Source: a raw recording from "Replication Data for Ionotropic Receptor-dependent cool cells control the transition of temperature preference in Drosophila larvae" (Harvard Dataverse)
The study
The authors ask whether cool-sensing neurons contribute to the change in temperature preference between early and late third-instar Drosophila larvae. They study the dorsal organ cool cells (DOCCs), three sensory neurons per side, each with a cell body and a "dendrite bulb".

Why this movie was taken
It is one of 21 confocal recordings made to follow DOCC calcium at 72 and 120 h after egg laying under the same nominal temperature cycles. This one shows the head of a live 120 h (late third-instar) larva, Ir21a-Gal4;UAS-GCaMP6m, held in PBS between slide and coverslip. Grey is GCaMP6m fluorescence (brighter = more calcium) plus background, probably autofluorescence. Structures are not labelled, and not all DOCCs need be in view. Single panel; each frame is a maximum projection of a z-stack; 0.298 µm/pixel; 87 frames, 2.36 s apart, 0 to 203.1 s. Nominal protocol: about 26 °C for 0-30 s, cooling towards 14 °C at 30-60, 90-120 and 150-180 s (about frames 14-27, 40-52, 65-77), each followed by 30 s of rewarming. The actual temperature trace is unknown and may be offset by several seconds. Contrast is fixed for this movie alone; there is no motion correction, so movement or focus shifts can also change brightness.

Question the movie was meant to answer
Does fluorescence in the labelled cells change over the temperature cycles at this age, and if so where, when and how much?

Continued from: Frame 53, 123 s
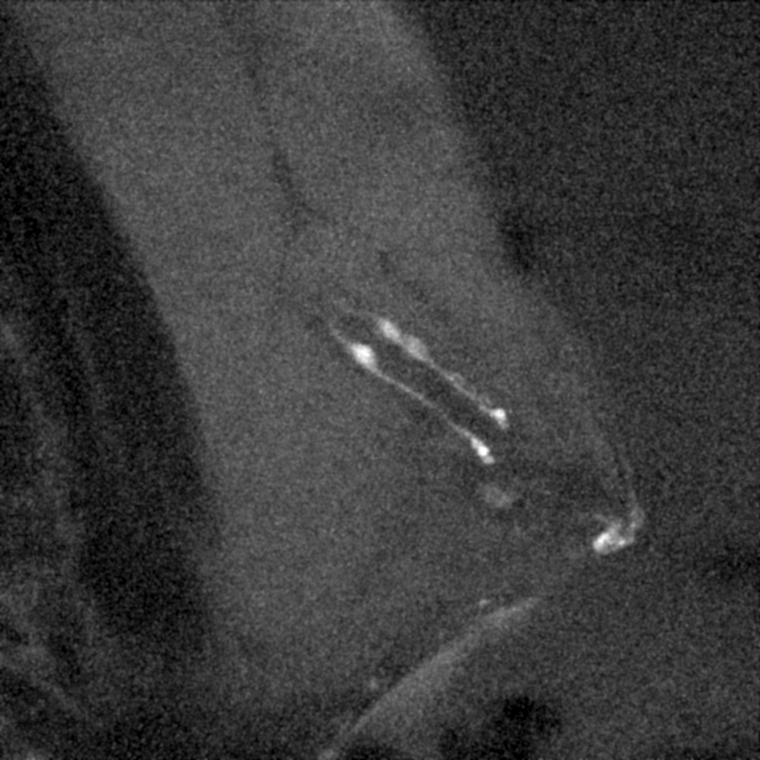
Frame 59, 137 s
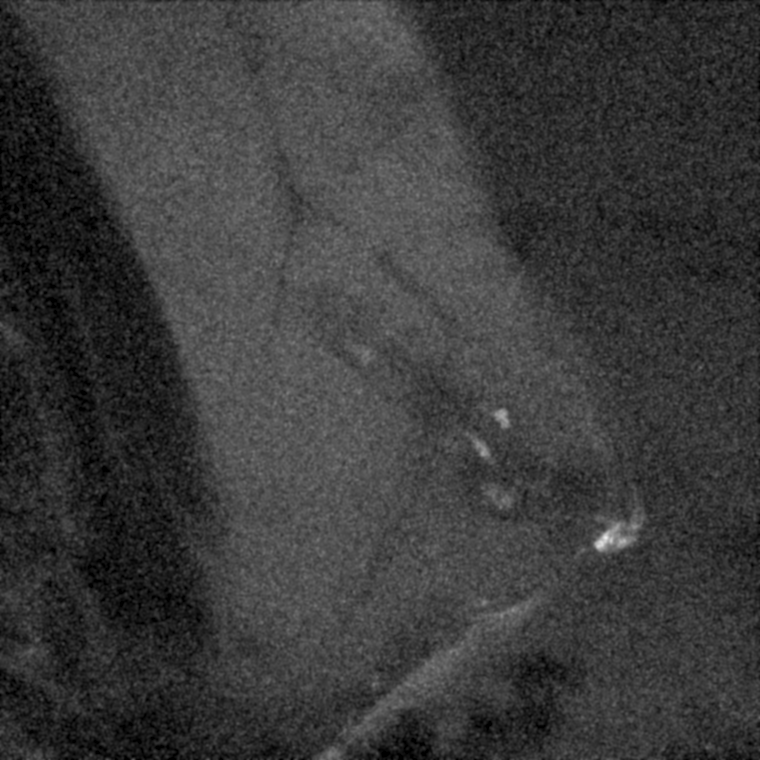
Both cool cells lose their calcium again on rewarming, repeating the first cycle's sequence. The neighbour's soma fades first, to half by about 126 s, and is almost gone by 130-132 s. The brighter soma reaches half at about 130 s and is only a faint trace by 137 s. The remaining patch and the cuticle-edge structure stay steady and the bulbs keep their positions, so defocus cannot explain the loss. Warming probably shuts the cold-activated receptors and lets pumps clear calcium.

The bulbs again outlast the somata and dendrites, staying bright to 132 s and then dimming at 135-137 s. Seeing this twice makes it a property of the cells, perhaps lingering receptor-driven influx, slower clearance or more reporter in the bulb. Both somata fall about 5 s earlier after nominal warming than in the first cycle; an offset in the real temperature or partial adaptation could cause this.

The swelling beside the neighbour's soma fades 2-3 s after it. At 125-130 s a second thin strand runs beside the neighbour's dendrite and ends in a small knot just short of the neighbour's bulb. That is what a third, B-type DOCC with a shorter dendrite would look like, so the swelling is now more likely a separate neuron than part of the neighbour.

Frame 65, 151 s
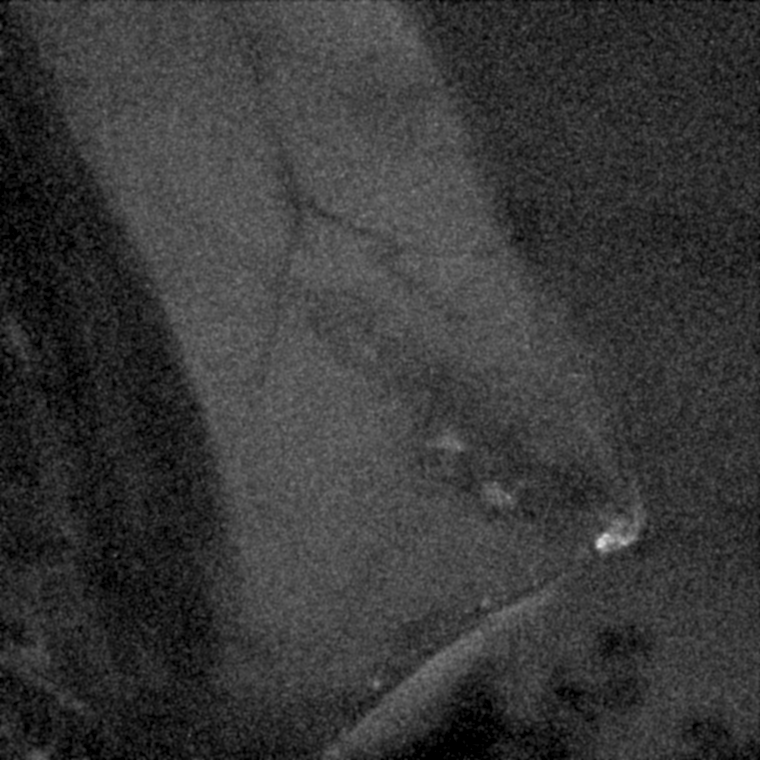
Both cool cells finish clearing calcium and sit at a low level as the third nominal cooling begins. The brighter soma's last trace fades into the tissue glow by about 144 s. The bulbs follow: the one probably belonging to the brighter cell is nearly gone by 142 s, while the other shrinks to a faint spot by 146 s. The farther patch and cuticle-edge structure stay steady, and the nearer patch has not yet returned, so this is mostly real calcium decline rather than the focus shift that clouded the first cycle.

The nearer patch reappears at 149-151 s as the dark branches sharpen, again close to nominal cooling, which strengthens the link between temperature change and movement. With both patches back in view, as at the start, the spindle soma is still not visible. Rewarming therefore probably leaves calcium below its opening level. Bleaching is a poor explanation, given the strong second response. Neither cell has responded yet.

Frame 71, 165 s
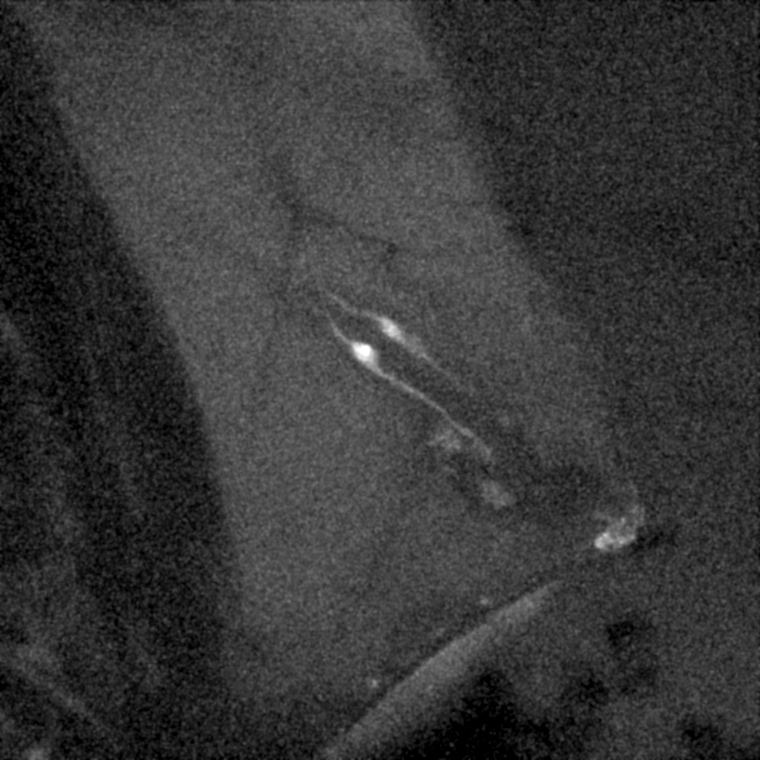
Both cool cells mount a third calcium response, so the pathway still works after two full cycles. The brighter cell stays dark through 156 s. At 158 s its inner axon is already near full brightness while its soma has made less than a third of its rise; the soma is near saturation by 161 s. Its neighbour shows only a faint axon at 161 s, then a bright soma at 163 s, keeping the same order for a third time. The patches and cuticle-edge structure stay nearly steady, so this is calcium entry.

The visible signal spreads along the brighter cell's dendrite from the soma outward over about 5 s, perhaps because voltage-gated entry dominates near the soma and axon, or because the thin outer dendrite takes longer to exceed the background. The bulbs are out of focus here, so earlier entry there cannot be excluded, and scanning order within each stack could account for part of the axon's lead.

The first rise came about 1, 4 and 8 s after nominal cooling in the three cycles. The tissue shift that accompanies each reversal still came near nominal times, at about 90 and 149-151 s, so late-starting cooling is not the likeliest cause. Adaptation, the low calcium left by rewarming, or a warmer starting temperature could explain the delay. The swelling beside the neighbour's soma again lags, becoming clear at 165 s, as a slower third DOCC would.

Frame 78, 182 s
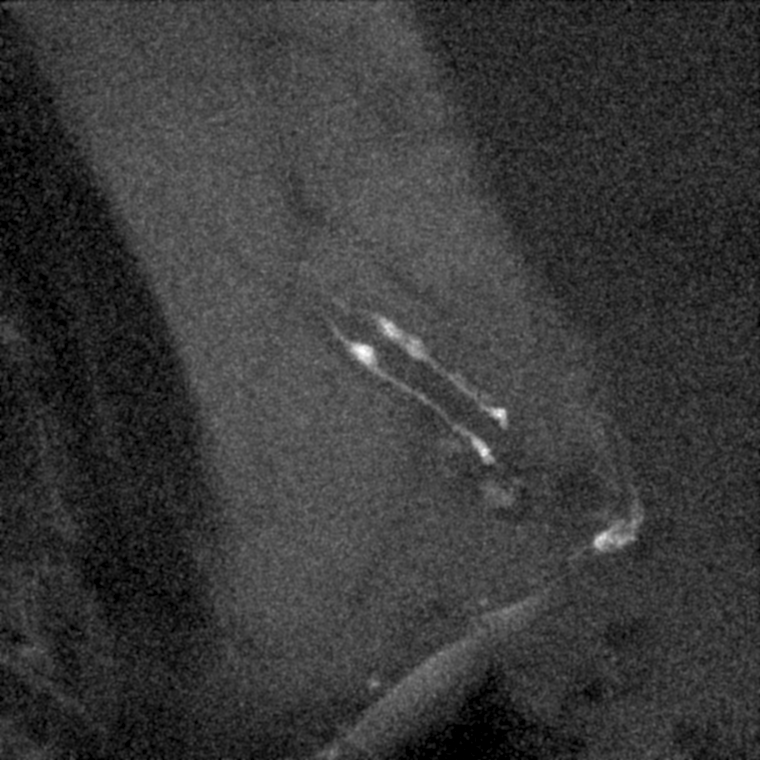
Both cool cells hold high calcium through the rest of the third nominal cooling, so the sustained response survives repeated cycles with little decay. The brighter soma stays near saturation to 179 s and is slightly less so at 182 s, when the inner axons and the neighbour's soma also look dimmer. That could be the first calcium loss on warming, but focus is changing too.

A faint trace marks the neighbour's dendrite ending at 175-177 s. Both bulbs then appear at 179 s and brighten by 182 s, while the nearer patch fades and the dark branches blur. This third repeat close to the nominal reversal again points to temperature-linked movement, so the bulbs' brightening cannot be read as calcium entry.

The swelling beside the neighbour's soma is now bright and distinct. As in the second cycle, a thin second strand partly separates from the neighbour's dendrite, with a faint knot short of the bulb, so the swelling probably belongs to a third DOCC with a shorter dendrite. Its axon is still not resolved.

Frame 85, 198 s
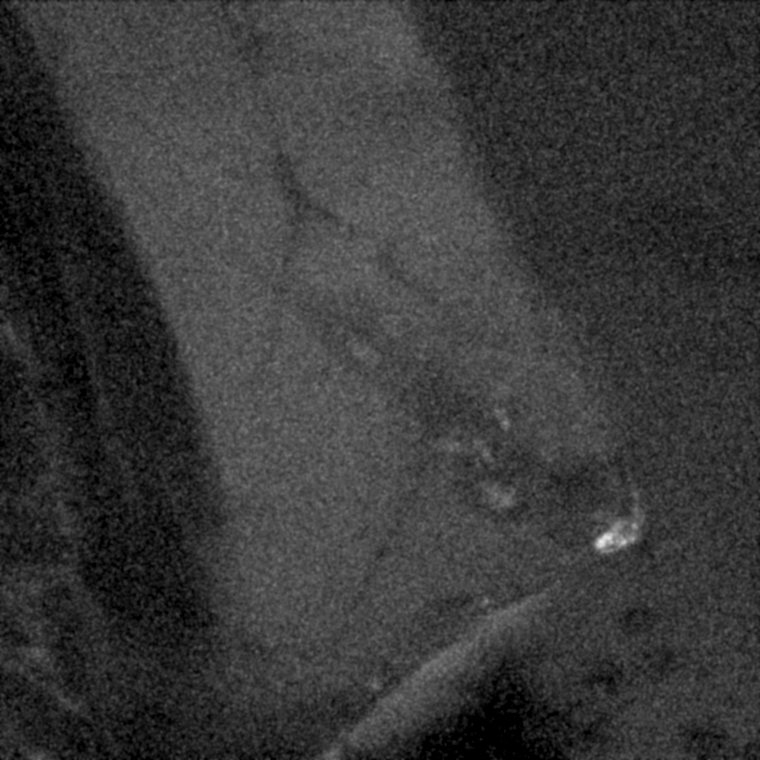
Both cool cells lose their calcium a third time on rewarming, in the same order. The neighbour's soma fades through 184-187 s and is nearly gone by 189 s, while the brighter soma holds to 187 s, drops at 189 s and is a faint trace by 196 s. The farther patch and cuticle-edge structure do not fade, so defocus cannot explain the loss. The bulbs again outlast the dendrites, dimming clearly by 191-194 s and nearly vanishing by 198 s.

The response has shortened each cycle: the brighter soma's high-calcium period runs about 47, 35 and 29 s, starting later and ending earlier after the nominal switches. A simple temperature lag would delay both ends. Losing time at both ends is what would happen if the cells needed colder temperatures to switch on, through adaptation or lower starting calcium, or if the temperature cycle itself drifted warmer. The brighter soma saturates, but its neighbour mostly does not, and the neighbour's rise was about 30% smaller in the second and third cycles than in the first. That fits a weaker response, although the focus differed during the first plateau.

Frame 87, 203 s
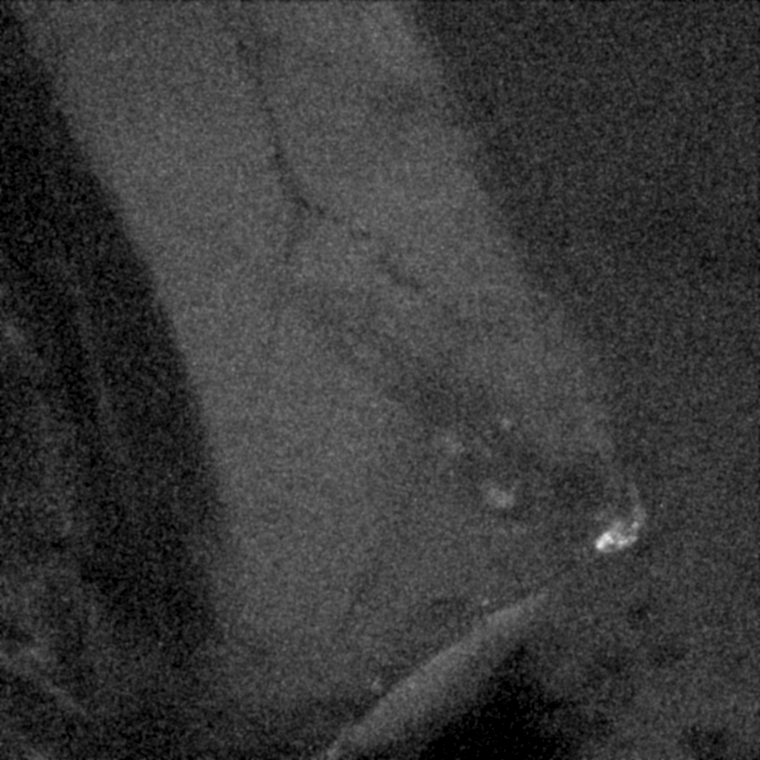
Both cool cells complete their third return to low calcium, with no new response by 203 s, when nominal warming still has about 7 s to run. The brighter soma's last trace sinks into the tissue glow. Its bulb is barely detectable by 201 s, and the neighbour's shrinks to a faint dot by 203 s. The nearer patch is only faintly returning, so the focus has not fully moved back to that of the opening frames, but the spindle soma is as dark as at 151 s, when both patches were in view. Calcium again probably lies below its opening level. Either warming actively suppresses the cells, or they were already partly active when recording began. The second is plausible, because in other work A-type DOCCs switch on near 32 °C during cooling from 33 °C, well above this baseline (PMC11459462).

At 120 h, then, this larva's DOCCs still respond to cooling: calcium rises in somata, axons and dendrites, persists through cooling and clears on warming, three times. Saturation and movement limit measurement of response size, especially in the bulbs, and one larva without a 72 h comparison cannot show whether sensitivity changes with age.

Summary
The dorsal organ cool cells turn falling temperature into calcium signals. In other work, cooling depolarizes the dendrite bulb through Ir21a, Ir25a and Ir93a (PMC5052030); depolarization then probably admits calcium along the whole neuron. Two bipolar DOCCs are clear here. A third is likely: a swelling in front of one soma brightens later and has its own thin strand ending short of the neighbour's bulb, which fits the slower, most anterior, shorter-dendrite B-type DOCC (PMC11459462). The two clear cells held a low signal until about 28 s, the brighter one sagging slightly. Three calcium rises followed, starting at about 31, 94 and 158 s, each filling somata, inner axons and dendrites. Calcium stayed high through nominal cooling, so the cells signal throughout cooling, not just at its onset. It then cleared during rewarming: the neighbour's soma had lost half its signal by about 71, 126 and 184 s, and the brighter soma by about 77, 130 and 188 s. Both were dark or nearly so by 83, 137 and 198 s. The cells left the imaged volume at 66 s, and smaller focus shifts recurred near the temperature reversals.

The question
Yes: both labelled cells change fluorescence over all three cycles, which this movie shows clearly for timing and place. Compare 0, 83, 151 and 203 s (frames 1, 36, 65, 87) with the plateaus at 61, 113 and 165-179 s (frames 27, 49, 71-77). The patches stayed nearly steady and the cuticle did not change with the cells during the rises and the soma losses, so calcium explains them better than focus.

Size is answered only partly. The brighter soma went from nearly invisible to about the display limit in the later cycles, so its peaks cannot be compared. Its neighbour saturates little, and its rise was about 30% smaller in the second and third cycles than in the first, with focus a possible contributor. Most of the bulbs' brightening is confounded by focus, but their later dimming happened at steady focus and is real. Without a temperature trace, threshold and lag are unknown; one 120 h larva cannot show an age difference.

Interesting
First, the brighter cell lights up earlier or more strongly and fades later than its neighbour in every cycle. The DOCCs may differ in threshold or receptor level. The order is secure, the cause is not: more reporter would also keep a cell visible longer. Ratiometric imaging with a measured, slow temperature ramp would separate these.

Second, compartments change in sequence. In the second and third cycles the inner axon brightens before the soma, and on warming the axon fades first and the bulb last; the bulbs lag their somata by about 4-5 s in the brighter cell and 7-11 s in the neighbour. Receptor-driven influx or slower clearance may persist where cooling is sensed. I am fairly confident of the bulb order, less so of the cause; the axon's lead is within about one frame, so scanning order could contribute. Faster imaging, membrane-tethered GCaMP with a calcium-insensitive reference, and Ir21a mutants would test it.

Third, the brighter cell's high-calcium period shortens (about 47, 35, 29 s), starting later and ending earlier, and its soma rests below its opening level after rewarming. Three sister recordings, two at 120 h and one at 72 h, show the same later starts and earlier ends, so this is not peculiar to this larva or age. Adaptation, warm suppression, initial partial activity or a temperature cycle that drifts warmer could explain it. Confidence in the pattern is high, in the cause low. Long warm baselines, recorded temperature and motion-corrected imaging would test it.

